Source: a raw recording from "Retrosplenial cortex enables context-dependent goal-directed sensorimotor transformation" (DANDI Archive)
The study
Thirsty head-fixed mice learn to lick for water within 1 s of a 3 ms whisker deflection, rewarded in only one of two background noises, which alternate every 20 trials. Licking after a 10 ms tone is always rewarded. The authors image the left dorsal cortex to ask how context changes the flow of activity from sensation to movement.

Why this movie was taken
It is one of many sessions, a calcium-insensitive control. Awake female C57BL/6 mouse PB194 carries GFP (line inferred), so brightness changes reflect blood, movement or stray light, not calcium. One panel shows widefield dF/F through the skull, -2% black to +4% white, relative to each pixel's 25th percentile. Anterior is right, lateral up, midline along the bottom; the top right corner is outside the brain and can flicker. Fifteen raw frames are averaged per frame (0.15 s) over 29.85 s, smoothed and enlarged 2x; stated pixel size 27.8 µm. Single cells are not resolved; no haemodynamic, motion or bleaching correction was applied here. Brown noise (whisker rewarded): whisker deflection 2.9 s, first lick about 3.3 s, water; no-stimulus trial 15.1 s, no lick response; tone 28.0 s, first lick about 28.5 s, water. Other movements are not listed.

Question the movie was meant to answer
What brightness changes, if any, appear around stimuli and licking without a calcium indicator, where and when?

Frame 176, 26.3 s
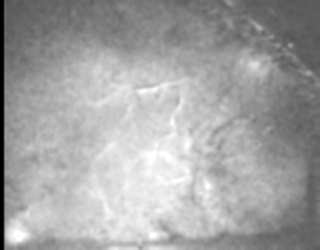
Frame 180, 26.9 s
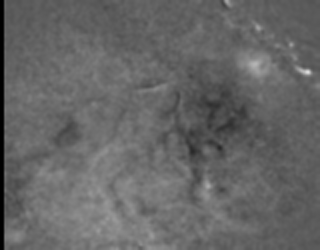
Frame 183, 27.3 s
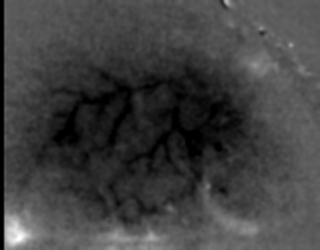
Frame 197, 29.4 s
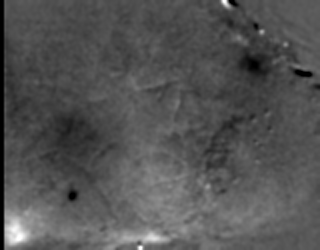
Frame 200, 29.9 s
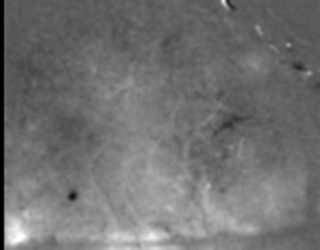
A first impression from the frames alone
A compact, sharp-edged dark spot appears about 0.3 s after the tone lick and persists. Seen: the spot is absent at 28.1 s, clear at 28.9 s and still present at 29.4 and 29.9 s. It barely moves as the brain settles and seems slightly smaller at the end. It follows no vessel, and no comparable spot appears elsewhere in the sheets. Inference: signals from tissue blur through bone, so such a crisp edge favours something superficial, such as a splashed water or saliva droplet or debris on the skull; the onset just after the first lick and water fits a droplet. A surface vessel event, such as a tiny bleed or a focal swelling of a venule, is less likely but would matter. If it is a droplet, reward delivery can add a local, trial-locked artefact that no calcium control model expects.

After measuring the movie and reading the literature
A dark speck appears once during licking
Once, just after a mouse began to lick, a dark dot about 0.2 mm wide appeared over the rear of its brain within about 0.15 s and stayed unchanged for the remaining 1.2 s of the recording; it is more likely something small in the light path than a change in the brain, but its identity was not tested.

The tests that would identify this spot cannot be run: raw 100 Hz frames, raw fluorescence, later minutes and face video are missing. The reader's main argument, a crisp edge, failed. What remains is one event in 1 of 6 movies, after 1 of 8 rewarded first licks.

This GFP control has no calcium indicator, so darkening means blood, movement or the light path. Over posteromedial cortex a site that stayed featureless for 28 s (-0.02 +/- 0.10%) goes dark in frame 192 (28.65-28.80 s), about 0.15-0.3 s after the first lick, and stays dark to the end. That is seen and exceeds noise.

The shrinkage and hard rim are display clipping. With the clip modelled, size and integrated deficit show no clear trend (174-225), though a second fit gives a deeper, poorly constrained value early (4.2% in frame 193 against about 2.8% later) and a centre 1-2 px higher. Unclipped, the spot is a smooth peak about 0.18 x 0.23 mm, no sharper than vessels.

I infer something small in the light path (about 80%): debris or a droplet on the glue-covered, intact skull, or a bright speck leaving, which would look the same. The support is its behaviour: abrupt onset, fixed position, no connection to the adjacent vessel, and no clear evolution for 1.2 s while tissue brightens. A vascular event (about 10%) is less likely because induced bleeds grow over seconds (PMC3197572), but the comparison is imperfect. A reward droplet is not shown: there is no rim, the spout is on the right, and seven other rewarded licks lack it, one of them too late in its clip to test.

The other five movies contain no comparable event. A template search that recovers 22-24 of 25 injected spots per movie at r>=0.8 gives at most r=0.89 there, against 0.93 here. The margin is modest, because vessels also pass r>=0.8 at 11-30 time points per movie; sampled frames show no isolated persistent dot.

Averaging and baseline subtraction could not make a local step (inference), but they hide its true speed and whether something dark arrived or something bright left. In the passages read, the paper shows controls as image series and mentions no such event. Lasting occlusions of glue-cleared skull are known (PMC13012183). Only the sudden onset of one speck is left over: an ordinary one-off, probably artefactual.

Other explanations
(1) Reward droplet, about 20-25%, inside the artefact class. For: onset 0.15-0.3 s after the first lick. Against: 1 of 8 rewarded first licks; no rim; spout on the mouse's right, spot over left posterior skull. Untested: lensing in raw fluorescence.

(2) Focal vascular event, about 10%. For: blood darkens GFP; the width equals vessel width; checks do not exclude modest early change. Against: complete within about 0.15-0.3 s and then no clear growth. Laser-ruptured arterioles gave a red-cell core of 78 +/- 23 µm by 3 s (PMC3197572); blur through bone could enlarge the apparent size, and other vascular events are not covered by that comparison.

(3) Brain movement over a fixed feature, about 5%. Against: no bright partner, no return. A pre-existing 2.5% speck shifting with tissue would be seen only above about 0.3-0.5 px (calculated); pre-event dipoles match controls. True shifts are unknown, so this test is weak.

(4) A bright speck leaving: identical after baseline subtraction; counted inside the artefact class.

(5) Camera or processing fault, about 5%. Against: smooth ellipse about 8 px wide, no repeated frames. Raw frames needed to exclude it.

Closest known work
Nearest, opened (keyword passages): PMC13012183. Drying artefacts and bubbles occlude parts of cyanoacrylate- and methacrylate-cleared skull windows, and caps guard against dust build-up. Same: local dark occlusion on the same type of window. Differs: lasting preparation faults. What is left as new is only the sudden onset of one speck in one recording, which is of no biological weight.

Opened (keyword passages): PMC12119086, GFP brightness changes from blood and movement, with licking named as a strong cause of brain movement; regional or cellular, not a fixed dot. Opened (keyword passages): PMC3197572, laser-induced microhaemorrhages; induced and expanding.

Not opened, search results only: PMC3567047, PMC11177117, PMC7332290. Searches in checks returned no report of a lick-time speck.

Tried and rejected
Shrinkage and sharp edge rejected as clipping. Simple blob and step scores do not set the spot apart: other movies reach 0.69-1.68 and 0.81-1.74 against 1.86 and 1.24 here. The template search separates it modestly: r=0.93 against at most 0.89 in other movies, and 0.89 at (187,145) in this movie, in the vascular field. Hits with comparable depth but poorer shape exist: other2 (83,221) at -2.3%, r=0.84, on a large vein that dims after licking, and other5 (212,49) at -2.0%, r=0.83, near the lateral edge. Frame-192 fits (amplitude 2-10%, shifted centre) are unreliable because most of the north-east side is clipped; no landing path is claimed. Smoothing, averaging and 25th-percentile subtraction could not create a local step at one site (inference); they hide its speed, the true edge and the sign of the object, and the clip boundary ends follow-up.

